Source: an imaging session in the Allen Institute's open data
# Cholinergic axons in motor cortex answer the moving spout, not the expected water

A mouse was given a water spout that crept towards it faster whenever one neuron in its motor cortex was active. It showed no clear sign of learning to drive that neuron, and after twelve minutes it grew slow to collect the water. All the while, the cholinergic axons running between its cortical neurons were being watched in a second colour.

These axons are often cast as carriers of reinforcement. Here they gave no detectable response to water, which was always predictable. They flashed when the spout took a step, when it was pulled away, and when the mouse began to lick. They went on answering the steps after the mouse had largely stopped twitching at them. And the neuron that controlled the spout joined its neighbours' activity most strongly once the mouse's interest had faded.

## The circuit and the task

Most of the acetylcholine in cortex comes from neurons of the basal forebrain, whose thin axons branch over wide territories. Their activity is known to follow arousal and movement (Collins and colleagues, 2023). Their parent cells also respond to reward, more strongly when it is a surprise (Hegedüs and colleagues, 2022). They are therefore candidates for telling a cortical circuit when it has done something worth repeating.

In this four-month-old male mouse, a virus injected at coordinates matching the rear part of the basal forebrain put a green calcium sensor into cholinergic axons. Cortical neurons carried a red sensor. One plane of primary motor cortex, about half a millimetre across and of unrecorded depth, was imaged 19 times a second for 17.5 minutes. It held 217 usable neurons.

Each of the 90 trials began with the spout withdrawing, followed by a tone. The brighter the controlling neuron, the sooner the spout took its next step. Nine steps within ten seconds brought it to the reward position, where a lick released water. It arrived on 81 trials. The experimenter twice made the task harder, lengthening the journey from about 2.4 seconds to between 7 and 8 seconds, and left it unchanged from trial 32 on.

For the first 70 trials the mouse was eager. It was already licking before 57 of 63 arrivals and typically collected the water in 0.1 seconds. In the last 20 trials it licked ahead of only 6 of 18 arrivals. It still took all but one of the drops, but typically after a second and once after 31 seconds. It was probably becoming sated.

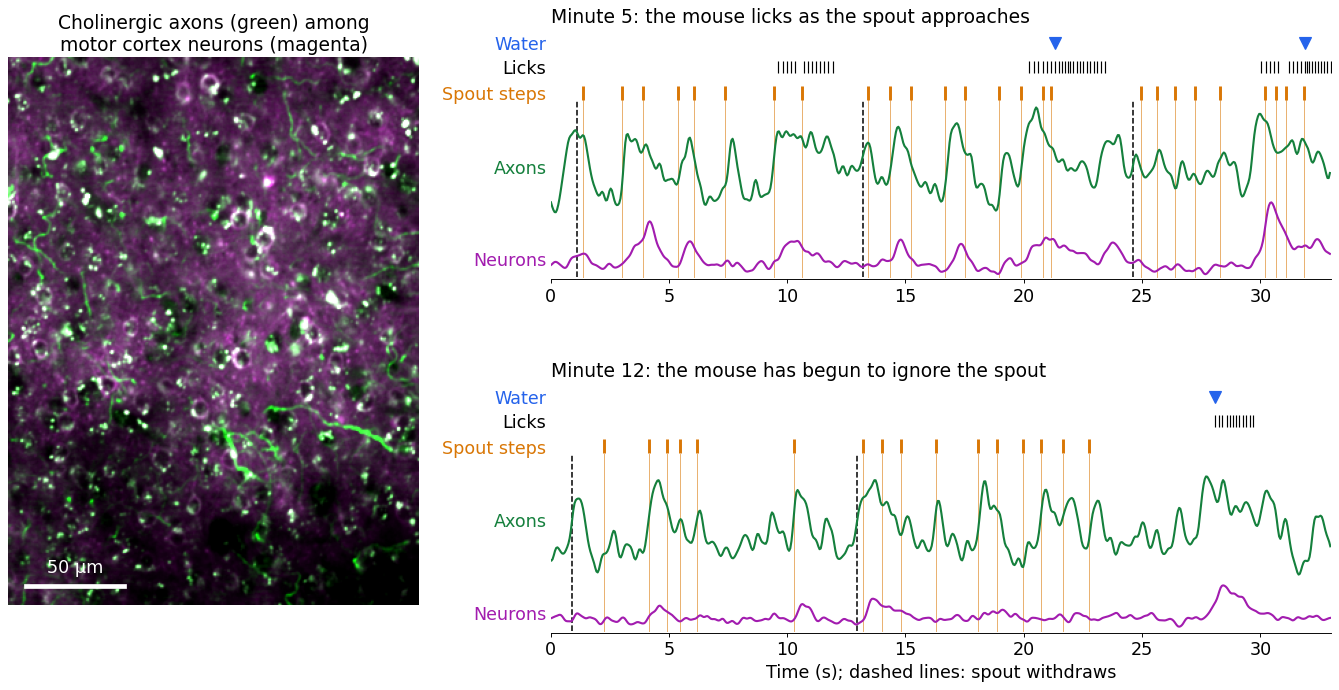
The picture shows part of the field, and the traces show half a minute from each phase. The axon trace pools the calcium signal of green fibres across the field, which is only a proxy for acetylcholine release. Its session average is set to 100, so one "point" below is one per cent of that average. The white specks, probably inert fluorescent granules, serve as a control for optical artefacts. All the measurements that follow come from this one session.

## 1. The axons share one signal, closely tied to movement

Axons in the left and right parts of the field, roughly a quarter of a millimetre apart, rose and fell together with a correlation of 0.79. Of 46 small patches crossed by an axon, 30 reliably followed the axons on the opposite side and only 3 went against them. Patches containing specks showed no such bias, with 28 following and 45 opposing. This part of cortex thus receives a largely common cholinergic message, whether from many synchronised cells or from the branches of a few.

Much of that message concerns the body. Tiny shifts of the brain, which betray the animal's movements, predicted 47% of the variation in the axon signal on held-out trials. All the task events and licks together predicted 33%. Both figures include a slow trend that alone gave 13%. The shifts are unlikely to be creating the signal optically, because the specks moved with the same tissue and barely changed in brightness. More probably the axons and the muscles receive a common drive.

## 2. The axons respond when the spout moves

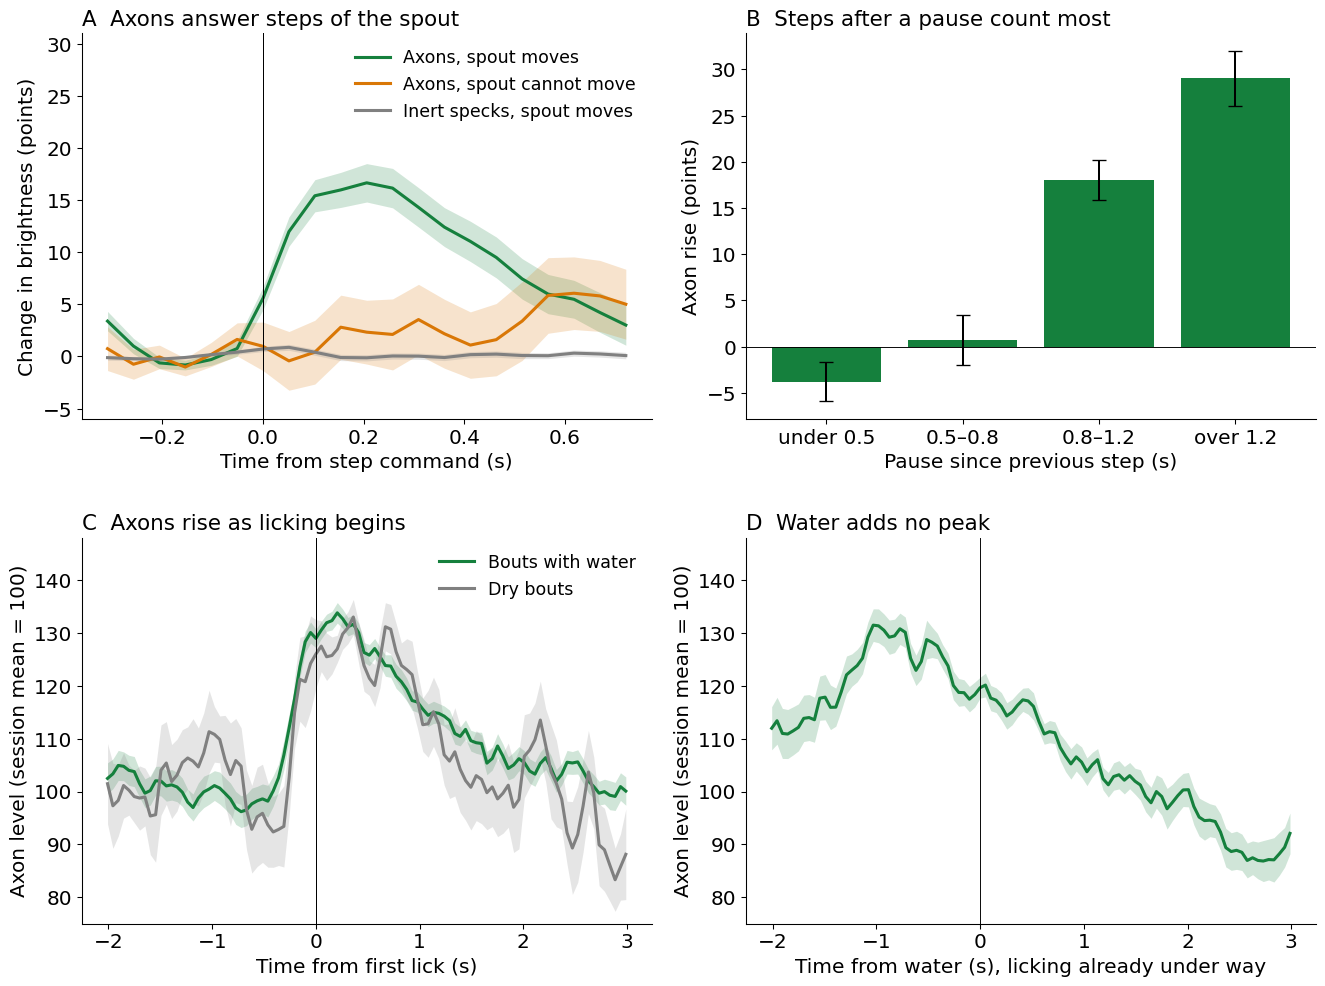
Away from any licking, and more than half a second after the previous step, a step of the spout raised the axon signal by 16 points on average (95% interval 13 to 19; 311 steps; panel A). The response peaked at about 0.2 seconds and had mostly faded by 0.7 seconds. The specks changed by 0.1 point. The withdrawal of the spout, a much larger movement, gave 36 points. Both responses were half grown within about one imaging frame, or 50 milliseconds. The withdrawal response was therefore well under way before the tone sounded.

Because the controlling neuron triggers each step, the axons might have been echoing cortical activity. The mouse's loss of interest supplied a test. On seven late trials the neuron went on issuing commands after the spout had apparently reached the end of its track, for the faint trace that the motor leaves in the images disappeared. These 73 empty commands raised the axons by only 3 points. Real steps earlier in the same trials gave 20 points. The axons seem to need the physical event.

Steps also made the mouse twitch, but the axons rose 60 to 80 milliseconds before the brain moved. On the stiller half of the steps they still rose by 10 points. Movement may enlarge the response, but does not appear to start it.

The likely trigger is the sound or vibration of the motor, or touch on the whiskers. Cholinergic cells at the rear of the basal forebrain are known to be especially responsive to sounds and to movements of the face (Robert and colleagues, 2021). This session suggests that such fast sensory signals reach motor cortex too.

## 3. A step counts most when it breaks a pause

The response depended steeply on the time since the previous step (panel B). After a pause of more than 1.2 seconds, a step raised the axons by 29 points. After 0.8 to 1.2 seconds it gave 18 points, and after shorter gaps it gave no further rise.

Part of this arises because the axons were still bright from the preceding step. Closely spaced steps did not go unanswered: they held the axons about 10 points above the course taken from equally bright moments without a step. But the pause mattered even after allowance for the starting level, each doubling adding about 6 points. The responses also did not grow as the spout came nearer (correlation with step number, −0.05). The axons behaved like a detector of fresh events that takes a second or more to recover, with no sign of counting down to reward. Adaptation in the sensory pathway, or in the cholinergic cells themselves, could produce this.

This shapes the feedback that the task provides. When the controlling neuron was active, steps came about 0.5 seconds apart and found the axons already bright. When it was quiet, the spout still crept forward about once a second, for reasons given below, and the steps evoked distinct flashes. Either way the axons stood at about 110 just after a step. The sharpest rises thus followed the neuron's poorest performance, but the level reached did not distinguish earned steps from unearned ones.

## 4. The axons surge as licking starts, and water adds no peak

The axons rose by 29 points at the start of lick bouts that ended in water, reaching half height about 0.2 seconds before the tongue first touched the spout (panel C). They rose by a similar 24 points in the 11 bouts that stayed dry.

On 41 trials the mouse had begun licking at least 0.8 seconds before the water came, which separates the act from its outcome (panel D). In the half second after delivery the axon signal fell by 7 points, although licking quickened from 4.7 to 5.7 licks a second. A second later it was down by 20. Knowing when water arrived improved the prediction of the axon signal on held-out trials by only 0.2% of its variance.

This agrees with the weak responses to anticipated rewards reported in the basal forebrain (Robert and colleagues, 2021). The approaching spout announced every drop, so there was little surprise to signal. The session contained no unannounced rewards, and a small response could hide within the decline from the licking peak and the last step.

## 5. The resting level sinks as the mouse grows still

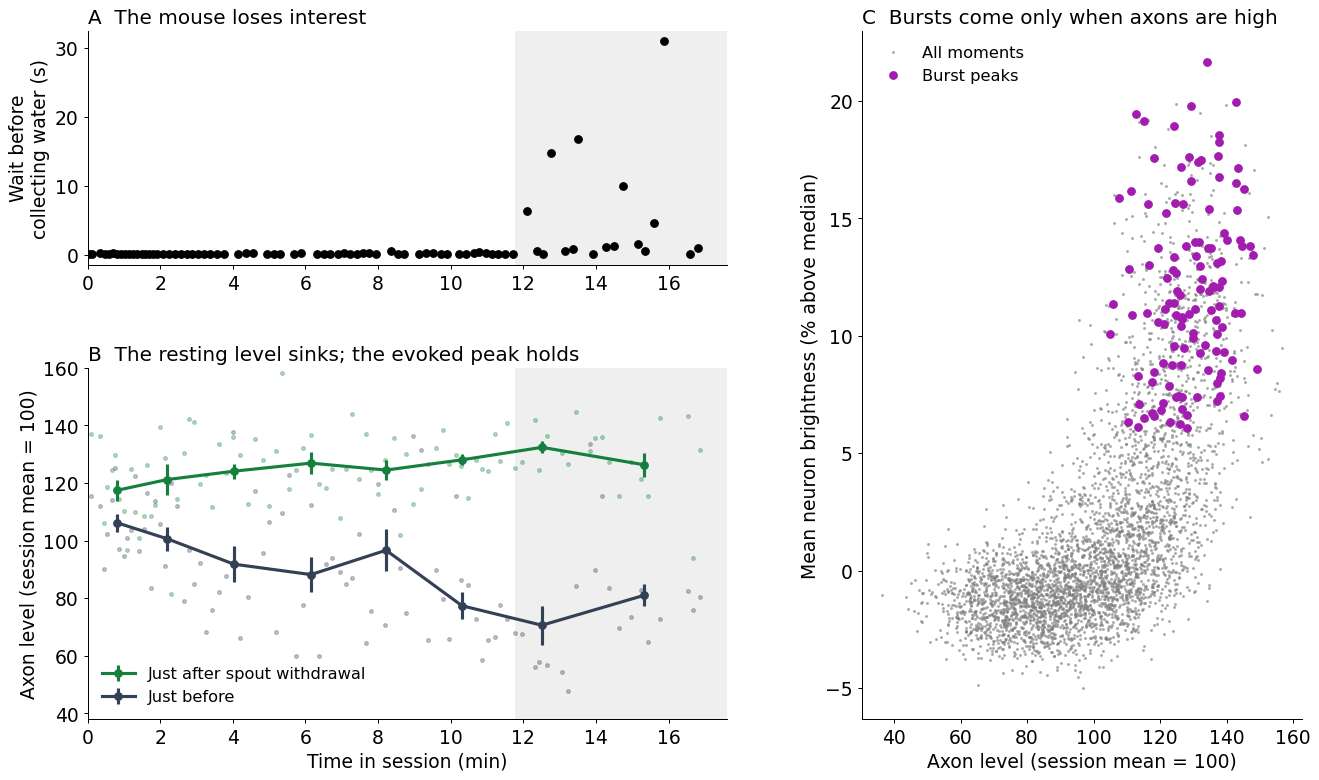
The long waits for water began abruptly (panel A), but the axons had been changing for minutes (panel B). Their resting level, taken just before the spout withdrew, fell from 106 in the first 17 trials to 76 in the last 20. The level they reached just after withdrawal went from 117 to 129. The response thus grew about fourfold, from 12 to 51 points, mostly because it started from lower down. A fairly steady early signal turned into separate flashes on a dim background.

Bleaching of the sensor should have lowered every peak, and the withdrawal peak did not fall. Other peaks did slip between mid-session and the end, from 137 to 124 at the start of licking and from 114 to 103 after steps.

The mouse was often not truly at rest before a withdrawal, and the axons' level followed its movement in the preceding second (correlation 0.7). In moments of equal stillness, away from steps and licks, the axons stood at about 93 up to trial 31. They then held at 75 in trials 32 to 50, 76 in trials 51 to 70 and 76 in the last 20. The true floor therefore dropped early, while the mouse was still eager, and did not move when it lost interest. The later part of the decline in panel B probably reflects a mouse that kept still more often.

The early drop may be a fall in sustained cholinergic firing as the arousal of the first minutes wore off. But the task was being slowed in those same minutes and the focus shifted slightly, so its cause is uncertain. Nor was the resting level a gauge of motivation from trial to trial. Once its slow trend was set aside, it did not predict how promptly or how vigorously the mouse drank.

## 6. Cortical bursts come with axon peaks, and both come with movement

The cortical neurons were mostly quiet between shared bursts lasting about 1.5 seconds. Of the 121 bursts, 72% fell within a second of a lick, against 38% expected by chance. The start of licking excited 69% of the neurons, or 42% on a stricter allowance for light from surrounding tissue. Withdrawal of the spout excited 17%, and single steps almost none. After water, about 50 neurons fell and fewer rose. The shared activity had almost no local structure: pairs 20 to 50 micrometres apart had a mean correlation of 0.08, and pairs over 300 micrometres apart 0.07.

Virtually every burst peaked with the axons above their median level, and 95% with the axons in the top third of their values (panel C). Movement marked the bursts about as well, with 89% falling in the top third of brain motion. The axons were not high long in advance, but climbed with each burst. They led the neurons by about 0.15 seconds, although the two sensors differ in speed and may account for some of that.

Only 41% of 276 prominent axon peaks came with a burst. The rest came with smaller movements and a smaller cortical rise, about a quarter the size. A cholinergic flash therefore does not guarantee a burst. In visual cortex, stimulating cholinergic axons does not by itself drive local neurons. It strengthens responses to other input in layer 5, though not in layers 2 and 3 (Yogesh and Keller, 2024).

Axons and neurons also drew apart in their response to steps. In trials 32 to 50, a step raised the axons by 21 points and, about half a second later, brightened the average neuron by 1.2%. In the last 20 trials a step still raised the axons by 18 points, but the neurons' small response was no longer detectable. The mouse's twitch at each step had meanwhile shrunk to a quarter of its size. Withdrawal of the spout, which continued to make the mouse flinch, still brightened the neurons by about 2%. Bursts dropped from 8.4 a minute in the eager phase to 3.8 at the end, without shrinking.

The simplest reading is that the neurons follow the mouse's movements, whereas the axons report both the movements and the stimulus itself. Whether acetylcholine also helps to permit the bursts cannot be told from observation alone.

## 7. The controlling neuron's late rise looks like a return to rest

Mice can learn this task within minutes, raising the controlling neuron's activity more than that of its neighbours (Daie and colleagues, 2026, preprint). Here the link worked: this neuron predicted the spout's journey time better than any other (correlation −0.70). But journeys did not reliably shorten at fixed difficulty. The neuron did grow more active over those trials, but as much between journeys as during them.

The mouse could earn water without learning. As is usual in this task, the threshold for moving the spout lay at about the neuron's resting brightness, so noise and background light kept the spout creeping. On 24 of the 81 arrivals the neuron produced no detectable calcium event during the whole journey.

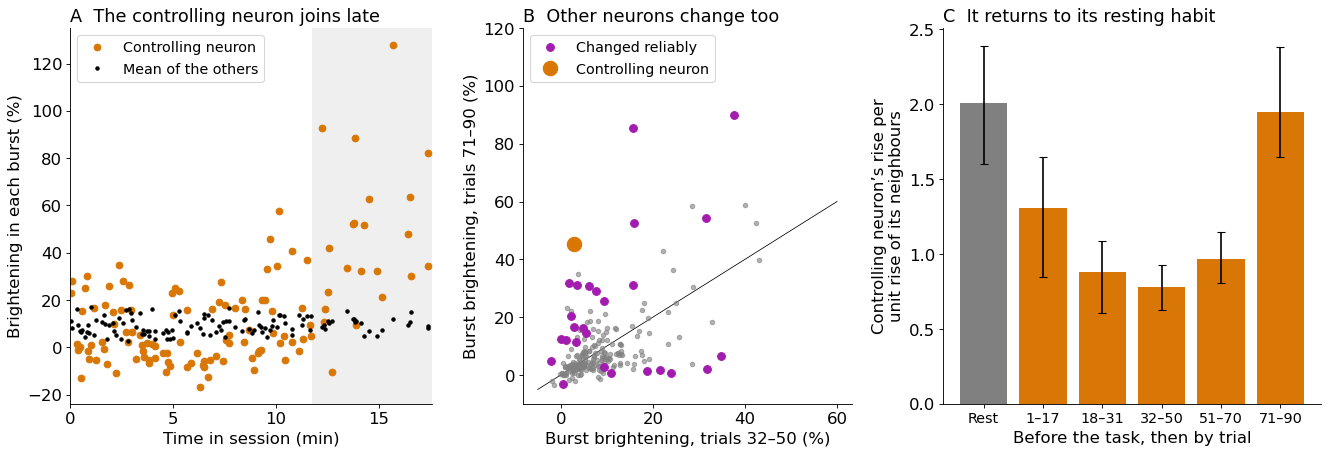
The neuron's clearest change was in population bursts (panel A). In trials 32 to 50 it brightened by only 3% during them. In the last 20 trials it brightened by 45%, one of the five largest gains among the 217 neurons. The average of the others hardly moved, from 9% to 10%. Taken alone, this would look like selective learning.

Three things argue otherwise. Most of the gain came as the mouse stopped collecting its water promptly, although it began about two minutes earlier. The neuron also had company, with some two dozen others reliably gaining or losing (panel B). The pattern of participation across neurons in trials 32 to 50 matched that of the next 20 trials with a correlation of 0.87. It matched the final block at only 0.54, lower than in any shuffle of the bursts. Changes in the cells' resting brightness, which would reveal a drifting focus, did not explain this.

Finally, the neuron had behaved this way before (panel C). During two minutes of rest ahead of the task, which held a handful of bursts, it rose 2.0 times as much as its monitored neighbours when they became active. That ratio sank to 0.8 during eager performance and returned to 2.0 at the end. The other neurons followed at rest showed only a weak return of this kind.

The neuron seems to take part in the bursts of an idle mouse and to be largely left out of those of an eager one. Inhibition that depends on the animal's state could do this. So could a change in the movements that accompany the bursts. Because interest faded as practice accumulated, some slow learning cannot be excluded.

## What the session suggests

In this mouse, cholinergic input to motor cortex carried a background that dropped early and otherwise followed movement, quick responses to the apparatus, and a surge at the start of action. None of these singled out success. The step response is still of interest for learning, because it returns a consequence of one neuron's activity to that neuron's own neighbourhood within a fraction of a second. Here many steps were unearned, and the axons ended up just as bright after those. That need not be why this mouse showed no clear learning, since other mice learn with the same kind of threshold. A session in which the spout moves only on real calcium events would help to show whether the same axons can act as a teacher.

